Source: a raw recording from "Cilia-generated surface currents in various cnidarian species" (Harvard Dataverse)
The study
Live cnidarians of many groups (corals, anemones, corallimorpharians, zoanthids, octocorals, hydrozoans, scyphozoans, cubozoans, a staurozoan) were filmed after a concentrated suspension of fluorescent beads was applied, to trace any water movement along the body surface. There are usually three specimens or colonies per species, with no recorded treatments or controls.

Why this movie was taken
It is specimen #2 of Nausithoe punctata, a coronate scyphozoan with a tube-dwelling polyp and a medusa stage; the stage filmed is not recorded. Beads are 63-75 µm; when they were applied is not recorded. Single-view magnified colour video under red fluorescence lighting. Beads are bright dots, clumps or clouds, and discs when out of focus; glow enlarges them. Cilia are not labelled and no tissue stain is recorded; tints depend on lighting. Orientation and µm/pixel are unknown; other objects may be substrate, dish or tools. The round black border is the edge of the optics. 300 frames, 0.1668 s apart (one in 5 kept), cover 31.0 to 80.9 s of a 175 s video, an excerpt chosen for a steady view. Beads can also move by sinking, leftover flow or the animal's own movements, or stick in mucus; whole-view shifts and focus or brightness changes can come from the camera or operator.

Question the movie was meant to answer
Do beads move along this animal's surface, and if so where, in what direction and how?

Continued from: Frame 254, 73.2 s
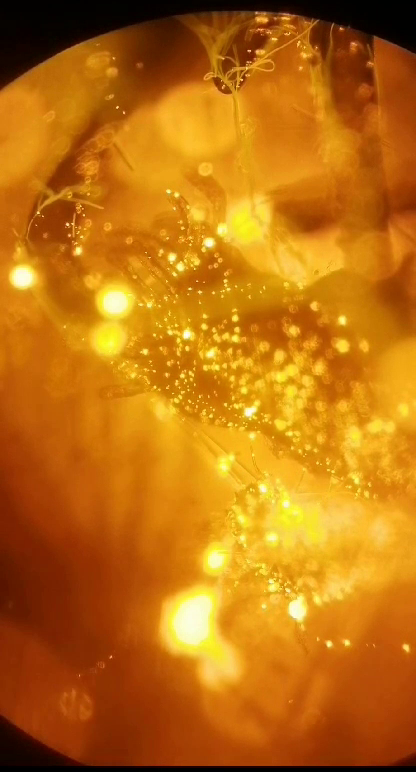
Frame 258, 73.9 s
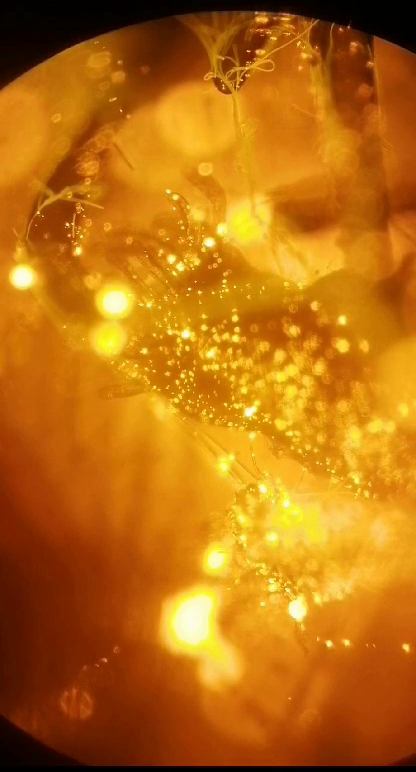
Water still carries the lower-left particles toward the animal, and their speeds now separate them into at least two layers. The leading speck and the small rear point advance by nearly equal steps over 0.7 s, while the clump between them covers less of that distance, continuing the lag seen at 73.2 s. The gap ahead of the clump widens and the one behind it closes, as expected of unlinked particles in sheared flow.

Focus supports a depth difference: the leader softens from a point into a tiny ring and the rear point also blurs, while the clump sharpens from a ringed disc. Particles drifting vertically or a slight refocus could cause these changes, but either way they probably lie at different depths.

The large settled beads stay put, and the ribbed disc barely creeps. On the polyp, the two beads continue inward over the tentacle crown, the second down the granular finger and the first close to the tentacle bases. The fingers and stalks show no clear bending. The beads' shared direction suggests a real inward path, but whether cilia or residual flow drives it stays unresolved.

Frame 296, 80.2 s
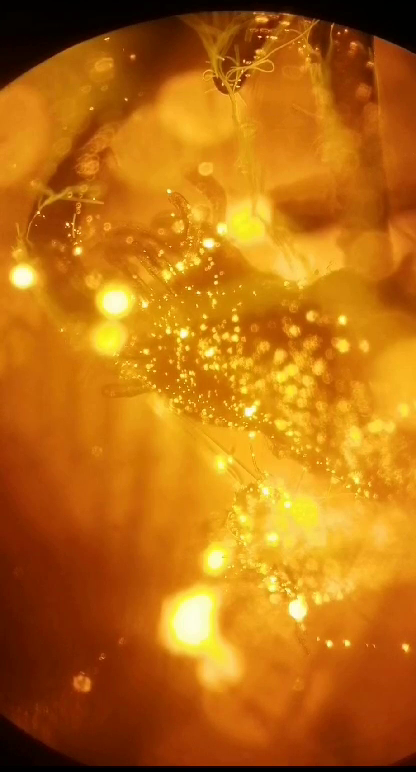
Two beads are passing inward over the polyp's tentacle crown. The first, from the granular finger's tip, reaches the tentacle bases beside other lodged beads by 80.2 s; the second follows from the same tip and covers about three of its own widths down that finger. The finger stays in place, so the beads move relative to it. Such repeated tip-to-base transport would deliver particles toward the mouth, as feeding cilia or mucus flow could, but weak water flow across the crown has the same heading and contact is not proven.

Water still carries particles along the lower-left route, and that route appears to slope through depth. Followers first show as faint discs, tighten into points midway, then blur again near the large settled bead, while the settled beads keep their focus. An inclined current could do this, as could sinking combined with inflow. The ribbed disc creeps steadily as it shrinks by roughly half and brightens, as expected of a suspended bead or clump coming into focus.

The slender fingers near the mass look more distinct and arched, but they had been arched earlier and sharpen in place, so refocusing explains this better than bending.

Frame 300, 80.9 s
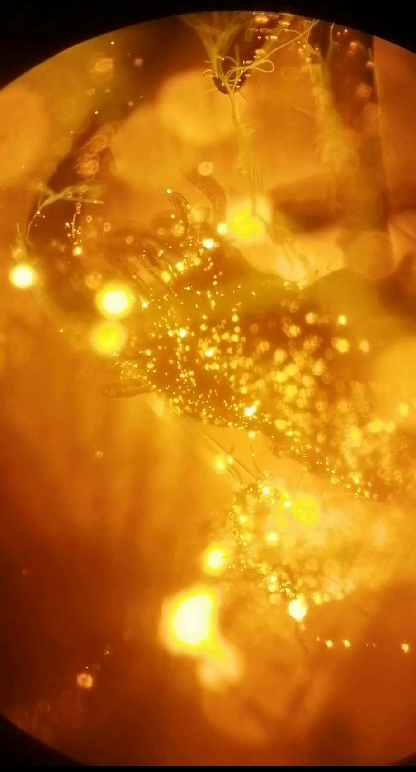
Water is still carrying loose particles toward the animal along the lower-left route, at two speeds. Over 0.7 s the leading speck, the one behind it and the tiny point beside the former ribbed disc take similar small steps. The disc follows roughly the same heading but covers less distance. The point and disc are side by side and both fairly distinct, so a depth difference alone now explains the disc's slow pace less well. It may be a heavier bead whose own settling partly opposes the current, though a modest depth offset in sheared flow remains possible. Farther out, a faint particle tightens toward a point while heading more directly across, so paths probably converge.

On the polyp, the first bead sits among the beads at the tentacle bases and still edges inward, and the second continues down the granular finger. The slender fingers keep their arch, giving no support for bending. By the end of this excerpt, beads have moved from tentacle tip toward the oral disc, and inflow through open water is well supported, although slower than at the start. Cilia are not shown to drive either.

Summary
Water around this *Nausithoe punctata* specimen, a polyp judging by its tentacle crown, carried loose particles toward it throughout 31.0–80.9 s, beside the branched stalk and along the lower-left route from the first frames. Fine specks also crossed its tentacle-bearing end, converging from opposite margins, at roughly a quarter of the open-water speed. This flow weakened: speed beside the stalk fell by about half, and over the polyp to about a third, while the lower-left stream held up until about 65 s. One large bead drifted outward at 31–41 s.

Several beads moved close to tissue. One below the main body crept in from about 43 s, passed a settled bead at 51–56 s and halted on a clump by 65 s. One left a tentacle tip at about 53–56 s and reached the tentacle bases by 80 s; a second followed from about 69 s. Many others stayed in place. The polyp's body and tentacles twitched together at 54.7–56.7 s, while settled beads and the stalk stayed fixed. Fingers sharpened in place, mostly through refocusing.

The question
Yes, some beads and many finer specks move over this animal, inward from tentacle tips and margins toward the oral disc, while beads farther down the body stay put. The paths are repeatable: two beads took the same route over one tentacle, without the tentacle bending. How they move is unresolved. Contact with tissue is not shown. In black corals, ciliary flow accelerates next to the tissue and can carry particles to the mouth (PMC13319206); here particles over the tissue were slower than those farther out, and the flow declined in several places, which favours leftover circulation slowed by drag, perhaps with sinking. Cilia or mucus may still carry the beads on the crown. Most moving specks look finer than the beads and may be debris. In sister specimen 3 fine specks also converged over the crown; in specimen 1 motion near the polyp was slower and partly outward, so the inflow is not constant across animals.

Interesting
1. Two beads passed in turn from one tentacle tip toward the tentacle bases (53–81 s), as food would on a ciliated or mucus-coated tentacle. Confidence is high for the motion, low for the mechanism. High-speed filming of the tentacle surface, and a repeat with cilia arrested, would test it.

2. The inflow slowed over 50 s, both in open water and over the polyp. A ciliary pump should keep its pace; circulation left from adding beads should decay. Confidence is moderate for the slowing, low to moderate for its cause. Longer filming in still water, and beside an empty tube, would separate them. The branched stalks show no zooids, so pumping by them is a weak idea.

3. The whole polyp twitched at 54.7–56.7 s, about when the bead left its tentacle tip. Confidence is high for the movement, low for a link, since the bead was already shifting. Filming many contractions with tethered beads would show whether twitching frees them.

